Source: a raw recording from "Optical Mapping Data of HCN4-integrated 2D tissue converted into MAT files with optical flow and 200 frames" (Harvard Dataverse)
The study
The deposit holds 25 high-speed optical mapping recordings of cultured 2D cardiac tissue described as HCN4-integrated (HCN4 is a pacemaker channel), with optical flow computed from them (not shown here). The project README lists neonatal rat ventricular cardiomyocytes and calcium imaging; both are inferred to apply here.

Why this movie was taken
It is one of a collection mapping activity across such tissue; no specific purpose is recorded, and it was not chosen for its content. Several recordings are probably repeats of one tissue. Single panel. Grey level is the authors' normalised signal: brighter means higher intracellular calcium (inferred). It shows change over time, not anatomy or single cells; dark grey can be resting tissue or no tissue. A 3 x 3 pixel spatial filter is listed. The baseline was removed, apparently by a temporal high-pass filter, so darkening after a bright phase and slow recovery can be artefacts. The 300 frames are each the mean of 2 stored frames (201-800 of 4000); 164 x 164 px enlarged 2x; fixed contrast -0.4 to 1.1. Unknown: frame rate, scale, indicator, HCN4 cell location, pacing or drugs, and the meaning of code 2 (perhaps dish or camera position).

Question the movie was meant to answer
Does the calcium signal change across the field during the excerpt, and if so where, when and in what pattern?

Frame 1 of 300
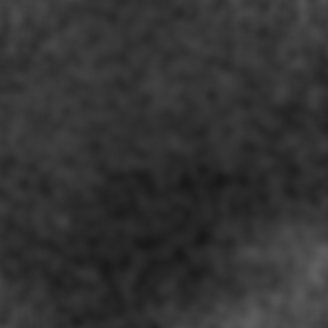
The system is a sheet of cultured heart muscle cells, inferred to be neonatal rat ventricular cardiomyocytes, in which HCN4 has been integrated somewhere unknown. In such cells generally, an action potential opens L-type calcium channels, and the entering calcium triggers ryanodine receptors to release far more from the sarcoplasmic reticulum. SERCA and the sodium-calcium exchanger then clear it. Gap junctions pass depolarising current to neighbours, so a beat normally crosses the sheet as a wave of raised calcium. HCN4 carries an inward current activated by hyperpolarisation, which can drive resting cells toward threshold and help them act as pacemakers. The recording tests whether, where and in what order the cells fire.

At this moment most of the sheet is probably between beats, since the calcium signal is uniformly low, with only faint mottling and no sharp wavefront. Calcium looks modestly higher in the corner farthest from the close-up and lowest in a broad band beside it. That corner could be finishing a transient or beginning one, and a single frame cannot separate these. The low band may be only an undershoot left by baseline removal, not calcium below rest. The close-up region shows no local release site.

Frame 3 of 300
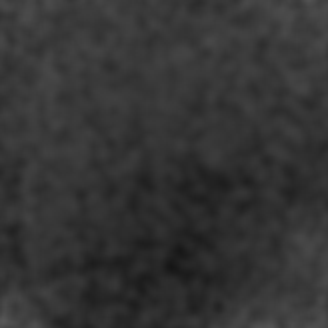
The cells in the corner that began with raised calcium are probably finishing a transient. Their signal falls from each frame to the next and by now is only slightly above that of their neighbours. This settles the earlier ambiguity in favour of decay, with no sign of a new upstroke. The fall fits SERCA refilling the sarcoplasmic reticulum while the sodium-calcium exchanger exports the rest, although baseline removal may steepen it.

The raised area also shrinks toward the corner, as if the tail of a wave that crossed the sheet before the excerpt were leaving there last. Even decay of a graded patch would look similar, so that direction is tentative.

The low band beside it persists, while cells on the far side of the band stay flat or creep up very slightly. That fits areas that fired earlier settling back, or the filter's recovery. No group of cells has started a new beat.

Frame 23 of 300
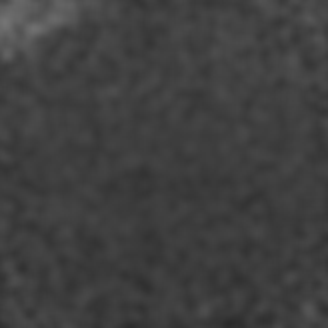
Cells in the upper-left corner have just begun a new beat. They were flat at frame 20, yet by frame 23 calcium has risen above the rest of the sheet in a patch with a fairly sharp inner edge. Such a rise within about three frames, after the much slower fade of the last transient, fits an action potential triggering near-synchronous ryanodine receptor release. The patch touches the border, so these cells may be pacing themselves, perhaps with HCN4's help, or may have been excited by a wave arriving from outside the view.

Before this, the remaining calcium in the opposite, lower-right corner shrank and was essentially gone by frame 13. The low band moved toward that corner and faded, leaving a nearly uniform sheet by frame 20. This strengthens the idea that the previous wave left there, though the low band itself may be filter undershoot. The rest of the sheet has had time to recover excitability and is probably ready to fire, but has not yet done so.

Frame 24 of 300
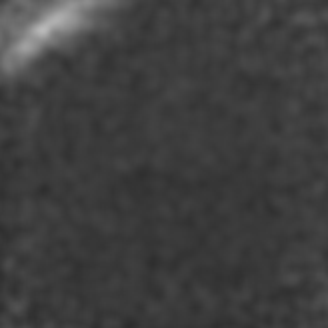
The beat is now spreading cell to cell. A band of cells angled across the upper-left corner has raised its calcium well above frame 23, and the inner edge of the active area has moved inward, further along the upper border than down the left one. Current through gap junctions is probably bringing resting neighbours to threshold, and each then triggers its own sarcoplasmic reticulum release. The cells ahead remain flat, so this is a travelling front rather than the whole sheet firing together.

The active band is nearly straight and does not bulge inward as a front from a single point in the corner would. That tilts the earlier choice toward a wave entering from outside the view, without ruling out a nearby pacemaker.

Cells behind the band, at the extreme corner, fired first yet show only moderate calcium. Decay within a frame or so would be much faster than the previous fade, so they probably give a weaker signal or a smaller transient.

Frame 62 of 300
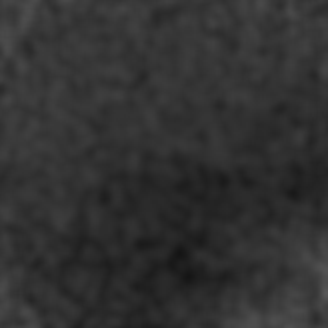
One beat has now crossed the whole sheet, from the upper-left corner to the lower-right, and calcium is nearly back to rest. The front advanced without a break, with flat cells ahead and a graded tail behind, as expected for gap-junction conduction followed by calcium clearance. Its speed was not uniform: it dropped to roughly half its entry speed in a belt about a quarter to a third of the way down, and rose again toward the end. Its long, gently angled shape further favours a distant source outside the view.

Conduction was most uneven just inside the right border. At frame 43 the front had passed along the border itself and bulged forward further inward, leaving a pocket of unfired cells between. Excitation converged on the pocket from all sides, and its cells fired at about frame 46, roughly two frames later than their surroundings would predict. By frame 49 they and the main front formed two bright limbs meeting at the border. Weak coupling or lower excitability probably delayed them. No wave turned back.

A second, wider indentation followed at frames 50-52, as limbs along the right and lower borders closed around the lower-right cells. The last to fire, at about frame 53, lay against the right border just above the corner. The lower-right cells now hold the last faint calcium, behind a low band. This closely matches the opening frames, so the previous beat probably took a similar route. Recovery from below the pre-beat level may be filter undershoot.

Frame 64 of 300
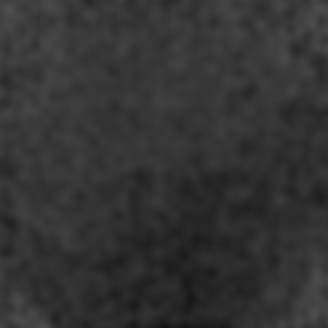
The last cells to fire, in the lower-right corner, are still clearing calcium, and no new beat has begun. Their remaining signal shrinks toward the right border over these two frames, while the low band keeps edging into the area they have vacated. This slow, graded loss fits continued SERCA uptake and sodium-calcium exchange at the end of a transient, much slower than the upstroke that started the beat. The band still cannot be read as calcium below rest, because baseline removal could produce it.

Cells in the upper half, which fired earlier, are nearly level and change no more than the frame-to-frame flicker. The lower-left corner stands out only against the low band beside it: its own signal is close to the resting level. Its cells gave only a weak transient when the wave passed, so they have little undershoot to recover from, and nothing there suggests a new focus. The sheet is repeating the quiet phase seen early in the excerpt, with the earliest-fired cells probably closest to full recovery of excitability, although calcium alone does not show that.

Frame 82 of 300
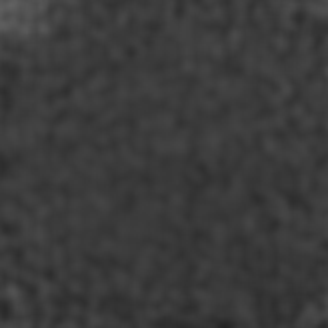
Cells in the upper-left corner have started another beat, after the sheet came fully to rest. At frame 79 they stood out little from the flicker, but by frame 82 their calcium is clearly raised in a patch that reaches the border, while the cells ahead remain flat. As before, the quick rise fits triggered sarcoplasmic reticulum release. Spread inward is not yet visible.

In the meantime the lower-right cells finished clearing calcium. Their last signal shrank into the corner by about frame 70, and the low band followed it and faded, leaving an almost uniform sheet by frame 79.

The same corner last became active at frame 23, so the cycle is about 59 frames. The opening frames resembled those near frame 62, which suggests the preceding cycle was similar in length. Such regularity at a fixed entry site fits a steady driver: a pacemaker, possibly HCN4-assisted, external pacing, or a circulating wave outside the view. Timing alone cannot separate these.

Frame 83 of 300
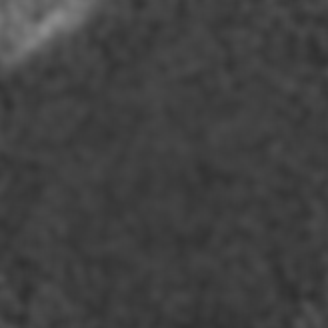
The new beat has begun to propagate. Within one frame, the raised calcium has grown from a faint patch in the upper-left corner into an angled band of cells whose inner edge lies further along the upper border than down the left one. Gap-junction current is probably bringing the next cells to threshold, since those just ahead of the band are still at rest and no second site has fired.

The band has the same nearly straight slant as at frame 24, one cycle earlier. Onset and first spread are thus both repeated after about 59 frames, so the same driver and conduction route probably serve each beat. This again suits a source outside the view, though a nearby pacemaker remains possible.

The extreme-corner cells again show only moderate, patchy calcium behind the band. That recurrence points to a lasting local property, either a smaller transient or a weaker optical signal, rather than a chance feature of one beat.

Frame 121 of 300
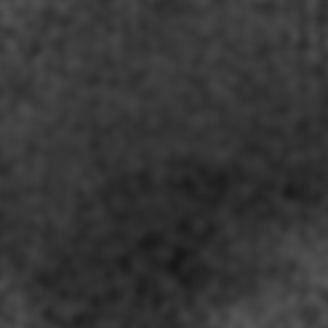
A second beat has crossed the whole sheet from upper-left to lower-right, and most cells have again cleared their calcium. The front advanced as a long, slanted band with resting cells ahead, consistent with regenerative gap-junction conduction, and it repeated the first beat's timing closely everywhere, including the slower belt in the upper part of the sheet. Cells in the upper-left interior were bright at frame 89 and already low by frame 102. Their transient is therefore short relative to the 59-frame cycle, leaving time for recovery, although baseline removal may exaggerate the shortness and the low phase.

The delay near the right border recurred: at frame 102 the front arched around unfired cells, and by frame 108 they had fired, leaving two bright limbs that meet at the border. This matches the last beat at the same phase, so a fixed feature such as weak coupling, altered cell alignment or lower excitability is more likely than chance incomplete recovery. The wave passed without block or re-entry.

The lower-right cells fired between frames 108 and 115 and hold the last calcium, closely repeating frame 62.

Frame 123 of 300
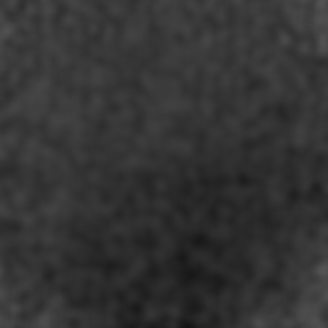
The lower-right cells, the last to fire, are still clearing calcium from the second beat, and no new beat has started. Their remaining signal shrinks over these two frames toward the right border and the extreme corner, while the low band moves into the area they leave. This gradual, graded loss again fits SERCA and sodium-calcium exchange working after release has ended.

Frame 123 falls 59 frames after frame 64 and shows nearly the same distribution, so recovery as well as onset and conduction appears to repeat from beat to beat. Because the filter would treat identical beats identically, this repeat does not show that the low band is real.

Cells in the upper half stay level. The slightly raised patches in the upper-right and lower-left corners are close to the flicker and do not spread, so they do not indicate a new focus. If the driver holds its rhythm, the upper-left corner should fire again near frame 141.

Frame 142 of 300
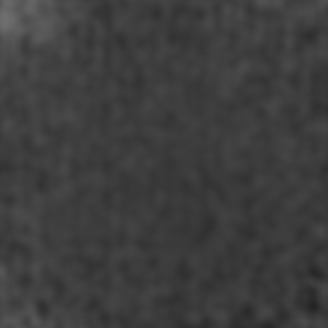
The upper-left cells have fired again, starting a third beat close to when the rhythm predicted. They were indistinguishable from flicker at frame 139, but by frame 142 their calcium is raised in a patch reaching the border, probably from triggered sarcoplasmic reticulum release. The cells beyond it are still at rest, so inward spread is not yet visible.

Before this, the lower-right cells finished clearing calcium. Their last signal was nearly gone by frame 129, and the low band shrank toward the lower border and largely faded by frame 136, as after the earlier beats. The sheet therefore had a quiet interval before refiring.

The patch was first clear at frames 23, 82 and now 142, so successive cycles are about 59 to 60 frames; a one-frame difference is within the uncertainty of judging onset. This strengthens the case for a steady driver but still does not separate an HCN4-assisted pacemaker, external pacing or a circulating wave outside the view.

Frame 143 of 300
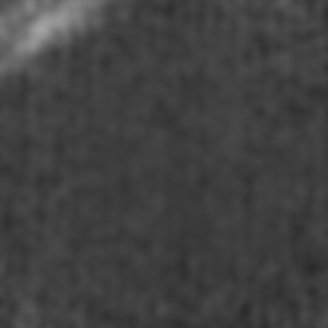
The third beat is now propagating. Within one frame, the upper-left cells have gone from a faint patch to a slanted band of clearly raised calcium, and its inner edge again lies further along the upper border than down the left one. Cells just beyond it remain at rest and no second site has fired, so gap-junction current is probably recruiting neighbours, each adding its own sarcoplasmic reticulum release.

The same stage appeared at frames 24 and 83, so early spread, like onset, recurs every 59 to 60 frames with a similar slant. A stable driver feeding one entry route remains the simplest reading, probably from outside the view, but its nature is still unresolved.

The extreme-corner cells are only moderately raised behind the band for a third time, supporting a lasting local property. Resting flicker is coarser toward the corners than in the centre, which tilts this toward a weaker optical signal, though a smaller transient remains possible.

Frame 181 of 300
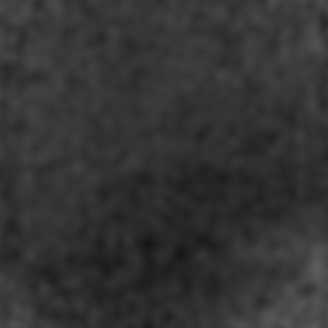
A third beat has crossed the sheet from upper-left to lower-right, and nearly all cells have again cleared their calcium. The front kept a sharp leading edge against resting cells and a more gradual tail, as expected when gap-junction current triggers rapid sarcoplasmic reticulum release and slower SERCA and exchanger clearance follow. Crossing takes roughly 30 frames, about half the cycle, while upper-interior cells bright at frame 149 were low by 162. The sheet therefore carries one narrow wave at a time, with ample time to recover.

Near the right border, the front at frame 162 again arched around unfired cells, which had fired by 168, leaving two bright limbs. A third recurrence makes a fixed conduction feature very likely, though weak coupling, cell alignment and low excitability remain indistinguishable. Excitation still passed without block or re-entry.

The lower-right cells fired last, between frames 168 and 175, and now hold only faint calcium. The low band behind them may still be filter undershoot.

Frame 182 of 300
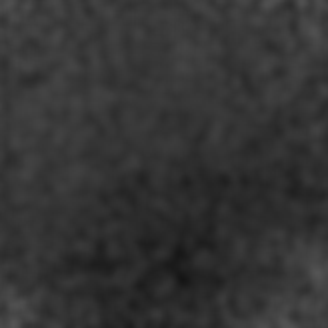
The lower-right cells are still clearing the last calcium of the third beat, and no group of cells has started a new one. Their remaining signal fades slightly over this single frame and is now strongest against the right border, while cells further inward settle toward the low band. The small step fits SERCA and the sodium-calcium exchanger finishing their work after release has ended, although baseline removal may contribute.

Frame 182 falls 59 frames after 123 and 118 after 64, and the residual calcium lies in nearly the same place each time, so the end of the beat is repeating as reliably as its start. Elsewhere the cells change no more than the flicker. The lower-left corner again stands out only against the low band, with its own signal near rest, and is not a new focus. If the driver keeps its rhythm, the upper-left cells should fire again near frame 200 or 201.

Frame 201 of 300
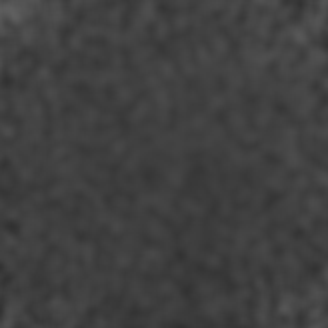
The upper-left cells are probably just starting a fourth beat, on the predicted schedule. Their calcium did not stand out at frame 198, but by 201 it is raised in a small patch at the extreme corner. The patch is only a little stronger than the flicker in the other corners, so its place and timing, 59 frames after the onset at 142, support this reading more than its size does. No spread is visible yet, and the cells ahead remain at rest.

Before this, the lower-right cells finished clearing the third beat's calcium, with most of their signal gone by frame 185 and only traces at the border by 188. The low band then shrank toward the lower border and had almost faded by 198. The sheet thus again reached a nearly uniform resting state before any new activity. If this onset is real, a fourth beat keeps the same interval, which fits a steady driver but does not identify it.

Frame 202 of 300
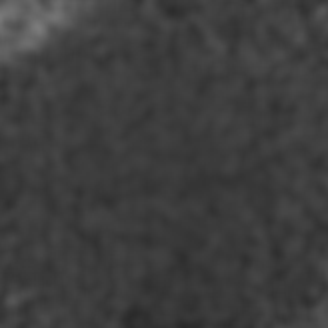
The fourth beat is now confirmed. Within one frame the upper-left cells have gone from a patch barely above the flicker to a clearly raised area reaching both borders, with a slanted inner edge against resting cells. The step is far faster than the fade of any transient here, which fits action potentials triggering sarcoplasmic reticulum release. Some of the growth is probably the first recruitment of neighbours through gap junctions, since the active area has enlarged inward, again further along the upper border than down the left one.

The calcium is still modest and patchy, so these cells look closer to the onset stage of frames 23, 82 and 142 than to the bright band that followed a frame later. The interval is therefore about 59 to 60 frames again. The same entry site and slant support a steady driver, probably outside the view, but do not identify it. The small raised spot near the lower-left corner is comparable to flicker and is not a second focus.

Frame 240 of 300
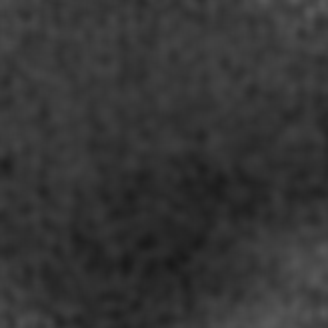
The fourth beat has crossed the sheet from upper-left to lower-right, and nearly all cells have cleared their calcium again. Its front stayed sharp against resting cells, and its left end advanced by similar steps between frames 208, 215 and 221. Progress of this kind fits regenerative conduction, in which each newly fired row supplies gap-junction current to the next. Behind the front, the slower graded fall fits SERCA and exchanger clearance.

Cells near the right border again fired late. The front arched over them at frame 221, and by 227 they were active, joining the bright limbs at the border. Four passages now show this delay without block or re-entry, so the feature is fixed, though its cause is unresolved.

The lower-right cells fired last, by about frame 232, and were already clearing calcium at 234. The extreme corner rose with them but stayed dim, as the other corners do, so its weak signal should not be read as cells still at rest. No beat has been dropped, suggesting that the cells recover comfortably within 59 frames.

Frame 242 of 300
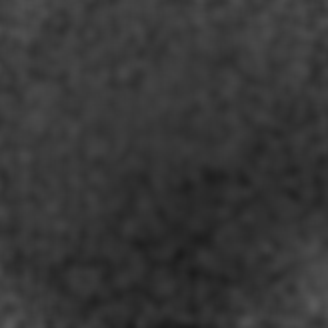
The lower-right cells, last to fire in the fourth beat, are clearing their remaining calcium, and no new beat has begun. Over these two frames their signal withdraws from the lower border and the interior, leaving only a faint patch against the right border and in the extreme corner. The loss is graded from frame to frame, as expected when release has ended and SERCA and the sodium-calcium exchanger remove what is left. The low band follows into the vacated area, but may still be filter undershoot.

Frame 242 comes 60 frames after 182 and shows a very similar residue, so clearance has kept pace with the rhythm through a fourth beat, with no visible build-up of leftover calcium. Slow drift would be hidden by baseline removal, however. The slightly raised upper-left and lower-left patches are within the flicker and do not spread. With an unchanged rhythm, the upper-left cells should fire again near frame 260 or 261.

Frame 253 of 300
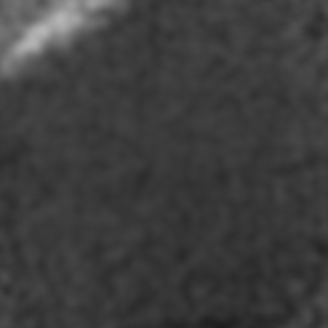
A fifth beat has entered the upper-left corner early. At frame 251 those cells were within the flicker; by 253 they form a bright, slanted band against resting neighbours, the stage seen at frames 24, 83 and 143. That puts this cycle at about 50 frames instead of 59 to 60, so my predicted onset near frame 260 was wrong and the driver is not strictly regular.

The lower-right cells had lost nearly all the fourth beat's calcium by 247, but the low band still lingers at the lower border, whereas it had almost gone before earlier beats. The sheet's quiet interval was therefore really shorter.

The entry site and slant are unchanged, so the timing probably altered upstream. A naturally variable pacemaker, possibly HCN4-assisted, a premature beat or a shortened circuit outside the view could each do this; constant-rate pacing alone is now less likely. The strong front suggests these cells had recovered enough to fire.

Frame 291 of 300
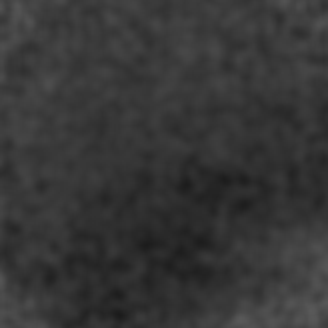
The fifth beat, although it came early, has crossed the whole sheet from upper-left to lower-right, and most cells have cleared their calcium again. It followed the same route: the front arched around late-firing cells near the right border at 272, those cells had fired by 278, and only a faint lower-right residue is left at 291, 38 frames on from the band at 253, as at frame 62.

Conduction was slightly slower, however. The crossing took about 0.8 frame longer than the 28.7 frames of the earlier beats between the same two regions, roughly 3%, and the extra delay built up evenly along the path. In heart muscle generally, conduction tends to slow when less recovery time has passed, because less sodium current is available (PMC3106008). That probably applies here. The border cells' local lag behind their surroundings stayed at about 2.4 frames, which mildly favours a structural or coupling cause over incomplete recovery. The calcium rise was only a few percent smaller, suggesting nearly complete sarcoplasmic reticulum refilling, although baseline removal blurs so small a difference.

The cycle was already about 50 frames at the point of entry, so the shortening arose upstream, in the driver or its path into view. The low band behind the residue still may be filter undershoot.

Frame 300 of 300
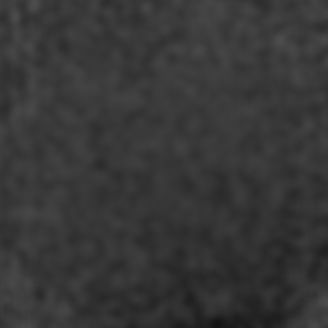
The lower-right cells have almost finished clearing the fifth beat's calcium, and the sheet is returning to rest with no sixth beat visible. Their residue shrank from a broad patch at frame 291 to the extreme corner by 295 and only a trace by 300, as expected when SERCA and the sodium-calcium exchanger work on after release ends. The low band followed toward the lower border and weakened, still possibly filter undershoot. Clearance after the early beat thus kept roughly its usual pace.

Slightly raised spots in the upper-left cells match flicker in other corners. Only 47 frames have passed since the band at frame 253, so even another 50-frame cycle would not yet show, and whether the driver stays fast or returns to 59 frames is unknown.

Overall, five similar waves crossed from upper-left to lower-right with one fixed delay near the right border. The route was the same each time and the speed nearly so, about 3% slower in the early beat, whereas the timing of entry was not fixed. The driver, including any HCN4 role, remains unidentified.

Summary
The system is a coupled sheet of cultured heart cells, inferred to be neonatal rat ventricular cardiomyocytes, that fires as travelling calcium waves. The frames show a fast rise in calcium, about 3 frames, at a moving front and a slower fade behind it. From other work, the rise reflects sarcoplasmic reticulum release triggered by the action potential, gap junctions carry excitation onward, and SERCA and the sodium-calcium exchanger clear the calcium.

The movie opens on the fading tail of an earlier wave in the lower-right cells. Five beats then entered at the upper-left corner, first visible near frames 23, 82, 142, 201-202 and 252-253. Each crossed to the lower-right in roughly 30 frames and left only faint residue there about 38 frames after entry. Within each crossing the front slowed in a belt in the upper part of the sheet and sped up near the end. Between beats the sheet became nearly uniform. The first four beats came 59-60 frames apart, and the fifth came after about 50 and crossed about 3% more slowly. A pocket of cells just inside the right border fired late each time, without block or re-entry. The extreme corners gave weak signals in every beat, most likely an optical limit. By frame 300 the sheet was again near rest.

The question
Yes, the calcium signal changes across the whole field, and the movie answers where, when and in what pattern clearly. Activity is a repeated, single, slanted wave from upper-left to lower-right. Entry shows at frames 23-24, 82-83, 142-143, 202 and 253, late firing near the right border at 43-49, 102-108, 162-168, 221-227 and 272-278, last firing in the lower-right near 53, 113, 173, 232 and 283, and final clearance at 62-64, 121-123, 181-182, 240-242 and 291-300. Times are in frames only, so rate and speed cannot be given in real units. The movie does not show what starts the beats or whether HCN4 contributes. The low band behind each wave may be a filter artefact: it is deepest where the transient was largest, as a filter would make it.

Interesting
1. The fifth beat came about nine frames early by the same route, and the cycle was already short at the point of entry. This could be a variable pacemaker, a premature beat or a shortened circuit outside the view. I am confident of the timing but not the cause. Three other recordings in the collection show the same route with fairly steady cycles, about 58-59 frames in two and 37-38 in one, but their conditions are unknown. Cells expressing HCN4 have sped up spontaneous beating in neonatal rat monolayers (PMC6337610). A longer, wider recording that includes the source, with and without an HCN blocker such as ivabradine, would test that role.

2. A pocket of cells just inside the right border fired about 2.4 frames later than its surroundings in all five beats, with excitation closing on it from every side. The lag was the same in the early beat. Weak coupling, cell alignment or low excitability could explain a fixed delay. I am very sure it recurs and unsure why. Pacing from other sides, then staining connexin-43 and cell alignment in the same area, would separate these.

3. The early beat crossed about 3% more slowly, with the delay building up along the path, and its calcium rise was only a few percent smaller. This suggests that excitability and the calcium store had nearly, but not fully, recovered by about 50 frames. Conduction that slows after a shorter rest is well known in heart muscle and is linked to reduced sodium current (PMC3106008). I am confident of the slowing, which exceeds the scatter among the other four beats, but it rests on one early beat. Pacing at progressively shorter intervals, with speed and unfiltered amplitude measured, would find the limit.

